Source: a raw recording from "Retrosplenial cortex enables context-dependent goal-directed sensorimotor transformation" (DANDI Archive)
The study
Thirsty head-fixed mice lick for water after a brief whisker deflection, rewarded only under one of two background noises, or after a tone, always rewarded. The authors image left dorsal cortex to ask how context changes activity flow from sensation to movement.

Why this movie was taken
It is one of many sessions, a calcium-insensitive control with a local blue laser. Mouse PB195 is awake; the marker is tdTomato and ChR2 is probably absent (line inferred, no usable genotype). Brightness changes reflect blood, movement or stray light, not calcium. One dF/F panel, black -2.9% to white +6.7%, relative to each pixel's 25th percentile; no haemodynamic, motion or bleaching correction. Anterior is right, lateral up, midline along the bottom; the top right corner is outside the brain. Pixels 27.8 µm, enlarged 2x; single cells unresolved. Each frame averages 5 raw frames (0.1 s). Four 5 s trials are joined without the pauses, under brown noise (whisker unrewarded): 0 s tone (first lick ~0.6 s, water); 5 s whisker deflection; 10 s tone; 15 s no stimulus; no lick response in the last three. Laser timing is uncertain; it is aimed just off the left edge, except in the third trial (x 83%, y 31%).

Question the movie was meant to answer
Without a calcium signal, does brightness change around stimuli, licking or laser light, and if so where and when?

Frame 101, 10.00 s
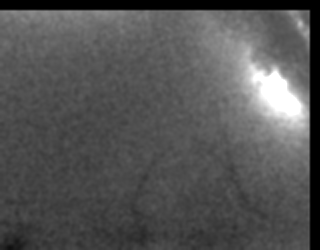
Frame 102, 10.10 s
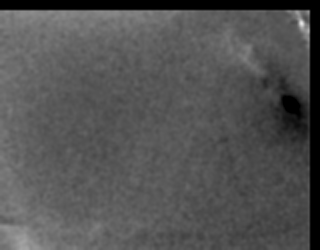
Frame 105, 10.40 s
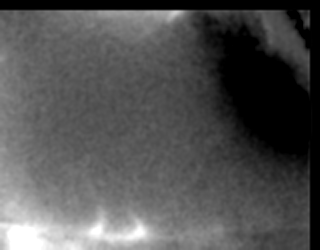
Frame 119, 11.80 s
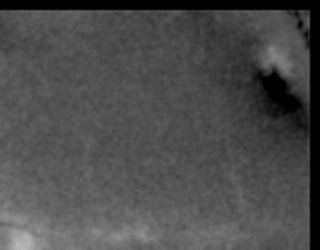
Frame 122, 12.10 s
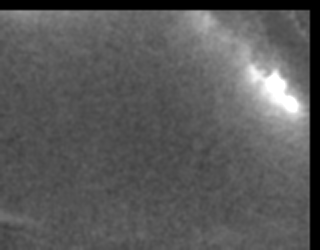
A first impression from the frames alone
The tone trial scored without a lick response carries nearly the same sustained pattern as the licked trial. Seen: after both tones the anterolateral zone stays very dark while the posterior midline and joined vein bases stay bright, to about 2.2 s and 11.6 s, and then collapse quickly. Background: only the first trial had a lick response. Inference: the mouse may have made a covert or missed lick, or a jaw or postural action without spout contact. If so, lick labels would not separate movement from no movement when testing context effects.

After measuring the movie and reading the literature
A "no lick" trial shows the lick-related picture
In a mouse whose brain label cannot report nerve-cell activity, one of two tone trials scored without a lick showed the same large brightness pattern as a licked trial, which probably marks a movement that the lick score does not capture, although no video was available to check.

What was not tested comes first: there is no face video, raw spout signal or second wavelength here, so the cause is inferred.

The mouse carries tdTomato, which does not report calcium. After the first tone, in a trial with a lick at about 0.6 s, the anterolateral edge darkened strongly while the posterior midline and vein bases brightened. After the second tone, scored without a lick response, the same map appeared: r=0.97, slope 0.91 on pixels clipped in neither trial. Whisker and no-stimulus trials in the clip reach slopes of only 0.19 and 0.04. Frames are not repeated. Two details need correcting: the dark zone is at the display limit, so its depth cannot be compared, and only the no-lick trial ended abruptly.

How often does this happen? Of two no-lick tone trials, one shows it. Of 16 no-lick-response trials in five movies, one shows it inside the response window. Four more show a strong episode at least 2 s after trial onset, in PB198 and in another session of PB195, and one frame in a further movie is borderline. For late episodes the label says only that no response came within 1 s, so ordinary later licks could explain them. Even for the second tone, contact after 1 s is not excluded. An earlier negative in two movies was invalid because of clipping; the repeated test, with positive controls, supports it for one and leaves the other borderline.

Movement is the most likely cause. The change begins 0.1-0.2 s after trial start, too fast for most blood responses, has opposite signs at two edges, and includes the corner outside the brain. The laser was aimed off the brain in one trial and inside the dark zone in the other, with the same map. An orofacial component is likely but less certain: the pattern precedes scored contact in three of three licked trials in two mice, yet it also arises without stimulus, and bracing or grooming could do the same. The maps differ between sessions and mice, so no universal signature is claimed.

The consequence for the study is modest. The authors track the jaw by video, restrict the main imaging analysis to the first 120 ms and mention late movement-driven activation. Brain movement with licking and chewing is already in print (PMC12119086), and PMC8285666 reports that anticipatory jaw and tongue movements were absent in miss trials on average. What remains is one example and a caution: no lick response does not establish no movement.

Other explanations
1. Licks missed by the piezo, or contact only after 1 s (about 25%, a subtype of the best explanation). For: same map and early course as the licked trial. Against: nothing decisive. Missing test: raw piezo trace.
2. Startle, bracing, grooming or other non-oral movement (about 20%). For: strong episodes without any stimulus in 369 and late ones in 269. Against: also in 3 of 3 licked trials; outlasts a startle. Missing test: face and body video.
3. Blood volume as main cause (about 5-10%; likely a late contributor). For: vein bases visible, slow recovery after trial 1. Against: onset within 0.2 s, change outside the brain, abrupt end of trial 3. Missing test: second-wavelength reflectance.
4. Laser light (under 5%). For: in trial 3 the laser aims inside the dark zone, and a small bright patch near x 272, y 59 at 11.6-12.0 s is unexplained. Against: same map in trial 1 with the laser off the brain; no spot found at known sites in 369, 375 or 278, though that check had no positive control.
5. Laser inhibition of contact with movement spared, if ChR2 were present (about 5%). The paper reports no lick change in ChR2-negative mice and fewer auditory licks with frontal premotor inhibition; genotype unusable.
6. Repeated footage or display clipping: excluded.

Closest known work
Nearest: PMC12119086 (opened in passages). It states that body movements shift the brain against the skull and that locomotion onset, chewing and licking (masseter use) are the strongest drivers. Same: calcium-insensitive fluorescence, licking as a source of brain movement. Differs: two-photon and widefield GFP; argues its own signals are mainly haemodynamic; no lick/no-lick comparison. Left as new: one single-trial example of a lick-like artefact map under a no-lick label.
PMC8285666 (opened in passages): same whisker-to-lick approach; tdTomato control with small midline and frontal signals, jaw/tongue tracking and a quiet-trial analysis. It reports anticipatory jaw/tongue movements absent in miss and correct-rejection trials, which speaks against covert movement being common. No single-trial edge artefact in the passages read.
PMC9905016 (abstract only): sounds evoke small body movements that predict visual-cortex activity; neuronal recordings, no lick score.
PMC6859494 and PMC9518861 (search listings only).

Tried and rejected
Threshold detector: rejected for 278 and 375, where clipping made its 4% drop unreachable; replaced by unclipped-pixel template matching with positive controls. Lick rhythm: lower-midline peaks at 1.9 and 3.9 Hz in the tone trials, but also 1.7 and 3.1 Hz in the quiet trials; 0.1 s averaging hides 6-8 Hz licking, so uninformative. Laser spots: none detected at known sites, without a positive control. Whole-field template correlation with clipped pixels: many high-r, low-amplitude frames, so r alone was dropped. Maps across mice (r=0.78-0.91) are weak evidence because framing and clipping differ; between the PB195 sessions r is only 0.67-0.69, with slopes 0.42-0.63. PB198's tone-lick map against 269 gives r=0.17-0.19, so the map is not a fixed signature across mice.

